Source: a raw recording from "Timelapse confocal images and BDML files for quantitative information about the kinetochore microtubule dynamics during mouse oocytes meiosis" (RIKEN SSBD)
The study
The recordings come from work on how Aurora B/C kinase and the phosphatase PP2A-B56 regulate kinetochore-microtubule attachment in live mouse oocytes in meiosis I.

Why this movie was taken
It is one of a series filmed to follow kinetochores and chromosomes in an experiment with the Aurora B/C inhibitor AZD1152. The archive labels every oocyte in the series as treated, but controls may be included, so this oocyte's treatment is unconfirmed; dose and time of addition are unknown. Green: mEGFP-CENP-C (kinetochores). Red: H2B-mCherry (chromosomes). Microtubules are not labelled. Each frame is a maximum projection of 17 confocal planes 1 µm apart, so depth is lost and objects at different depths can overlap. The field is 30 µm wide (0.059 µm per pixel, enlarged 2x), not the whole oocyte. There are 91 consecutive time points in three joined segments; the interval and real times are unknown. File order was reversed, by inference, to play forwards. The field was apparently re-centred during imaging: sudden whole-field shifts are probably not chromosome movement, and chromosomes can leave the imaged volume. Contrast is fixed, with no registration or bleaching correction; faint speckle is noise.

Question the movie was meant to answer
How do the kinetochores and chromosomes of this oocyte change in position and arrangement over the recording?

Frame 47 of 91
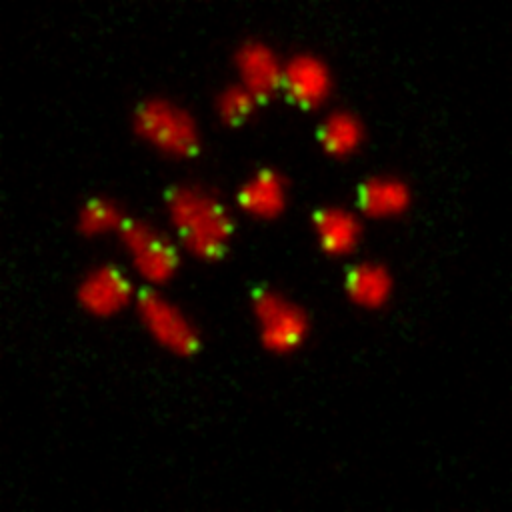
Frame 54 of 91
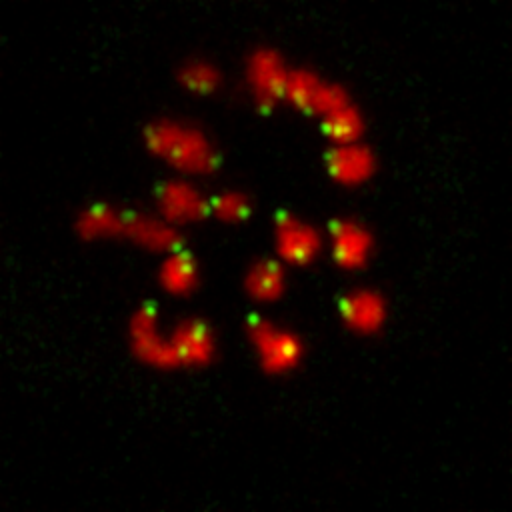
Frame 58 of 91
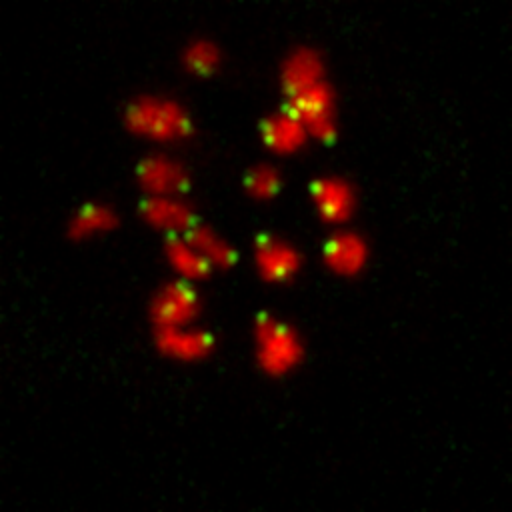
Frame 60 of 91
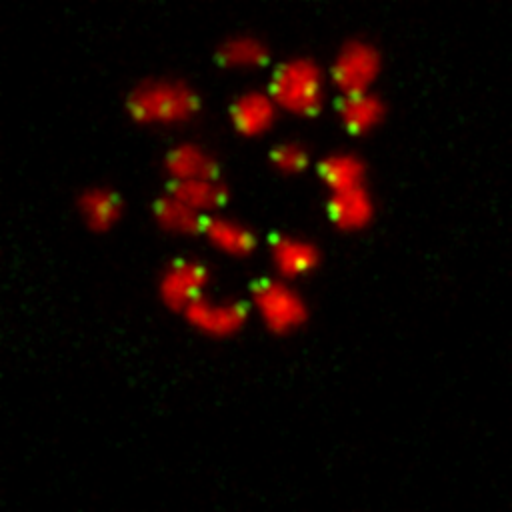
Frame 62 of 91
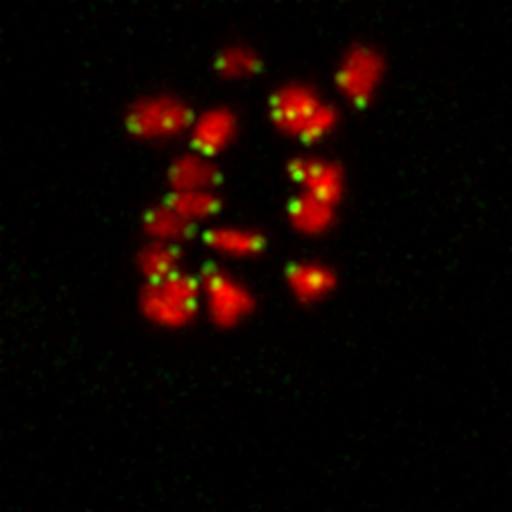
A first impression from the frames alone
The shared kinetochore axis appears to rotate progressively in one direction before final gathering. Seen: around frames 44-55 most stretched bivalents slope down to the right, by eye roughly 20-50 degrees. Around frames 60-65 they lie near horizontal. At frames 75-80 they slope up to the right by about 15-25 degrees, and at frames 83-86 by about 30 degrees. The notes report a shared axis but not this ordered turn. Inference: the axis-setting structure may turn by about 50 degrees or more while bivalents are still biorienting, so it may not be fixed when the first bivalents stretch. Alternatives are rotation of the whole oocyte, or different bivalents dominating the measurement at different times.

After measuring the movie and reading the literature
Chromosome stretching axis turns in one egg cell
In one of four mouse egg cells, the direction along which paired chromosomes were stretched clearly turned by about 65-70 degrees in the flattened image while pairs were still being aligned, although the surrounding cytoplasm turned by no more than about 15 degrees during the main part of the turn.

What could not be tested comes first. The movie is a flat projection without labelled microtubules, so neither the 3D angle nor the spindle itself was measured, and a clear large turn was found in only one of four oocytes.

In this oocyte the chromosomes spread into a ring with kinetochores facing inward, then homologous pairs are stretched one after another. The shared kinetochore axis holds near -40 to -45 degrees (down to the right) through frame 56, passes -21 in frames 57-63, +6 in 64-70 and +12 in 71-77, and reaches +25 in 78-84. So it is not a steady turn: about 50 degrees fall between frames 57 and 72. The direction survives stricter pair lengths and a red-only measure, rotated control frames return the known angle, and the join at frames 60/61 is crossed by a turning bivalent.

Individual bivalents turn. In frames 31-56 tracked axes have no net drift; in 56-76 five of six rise, mean 3.3 degrees per frame, and in 76-87 six of seven. One swings from -37 to +18 in nine frames. With every linked step counted, the drift is clear for frames 57-71 but not for 71-86, so changing membership may explain part of the last degrees.

In-plane rotation of the whole oocyte is a poor explanation here. A dim cytoplasmic ring follows the sample in seven of seven large jumps, yet its pattern turns only 5-15 degrees through frame 77, while the axis turns about 50. Two measurements do not help: registration of the chromosome group varies with method, and the short axis of the chromosome cloud does not follow the kinetochore axis. The second counts against rigid turning of a finished spindle and plate.

The best reading is that the pulling direction reorients within the cytoplasm of this oocyte. That the spindle causes it is inferred. Projection could have produced part of the angle: an axis that began partly along the line of sight, as the early ring suggests, would swing in the image as it tilts. Frame averaging and excerpting are unlikely causes, since single tracked bivalents show the turn.

Of three other oocytes, one turns about 30 degrees and then stays fixed for some 50 frames, one turns a similar amount but is poorly aligned, and one changes in the opposite sense. There is no general rule or handedness, and drug treatment is unknown.

The probable source paper could not be read. The nearest opened paper follows spindle growth and bivalent stretching in the same stage; passages read there and elsewhere report no shared axis turn in meiosis I. A spindle still forming its poles might be expected to reorient, so interest is modest. Raw z-stacks would decide.

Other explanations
1. Whole-oocyte rotation in the image plane: should turn the cytoplasmic ring equally; it turns 5-15 deg. May add that much; as whole cause about 5%. The ring is dim and may not be a rigid landmark.
2. Out-of-plane tilt of the spindle changing projected angles: the inward-facing ring at frames 37-50 and later columns fit an axis partly along z at first. Not excluded; about 40% as a substantial contributor, overlapping with the best explanation. Whole-cell roll out of plane: about 10%, untested.
3. Different bivalents dominating at different times: slopes within tracks are positive in 5 of 6 and 6 of 7, but three tracks are flat or slightly negative and later all-step drift is not significant. It likely contributes to the last 10-15 deg; as sole cause about 12%.
4. Pairing or splice artefact: opposed by red-only measure, length thresholds, positive control, and tracks across the splice; about 3%.
5. Bivalents turning independently through attachment correction: would not be expected to favour one direction, but with six tracks chance is not negligible; about 10%.

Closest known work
Nearest opened: PMC12457643 (passages read). Same: mouse oocyte MI, spindle growing from sphere to bipolar while bivalents stretch, spindle axis computed at each time from 3D chromosome positions. Different: passages read do not report how that axis turns. Left as new: a shared kinetochore-axis turn of about 65-70 deg in projection in one oocyte, larger than the turn of its cytoplasm.
PMC6063951 (passages read): a single asymmetric bivalent rotates relative to the spindle axis in prometaphase, Aurora-dependent; not a shared turn of many.
PMC7253481 (passages read) and PMC12214816 (passages read): spindle bipolarization by kinetochore Prc1 and MPS1; no axis turn in matched passages.
PMC4501430 (opened, word search had no match): MTOC fragmentation and regrouping into poles.
PMC6959240 (passages read): MI spindle-migration model with a rotational term; no measured prometaphase turn in passages read.
PMC8448345 (passages read): spindle rotation in mouse oocytes, but meiosis II at anaphase.
Kitajima 2011 (prometaphase belt; cited) was not returned by search and not read.

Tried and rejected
Rigid rotation of the whole group: depends on method and lag (frames 57-86: +25, +6, -7 by image at lags 1, 2, 3; +24 by kinetochores), so it bounds rotation only loosely; a synthetic +35 deg gave +38 against a baseline of +2. Frame-to-frame background speckle as landmark: correlations at most 0.09, unusable. Short axis of chromosome cloud: does not follow the kinetochore axis; counted against a rigid plate turn. Cytoplasmic ring in L11 and L14: r 0.17-0.50, too weak, and in L11 its best match drifts to 20-25 deg, so whole-cell rotation is not excluded there. Common direction across oocytes: rejected, L13 differs. Searches for spindle-axis reorientation in oocytes: no match.

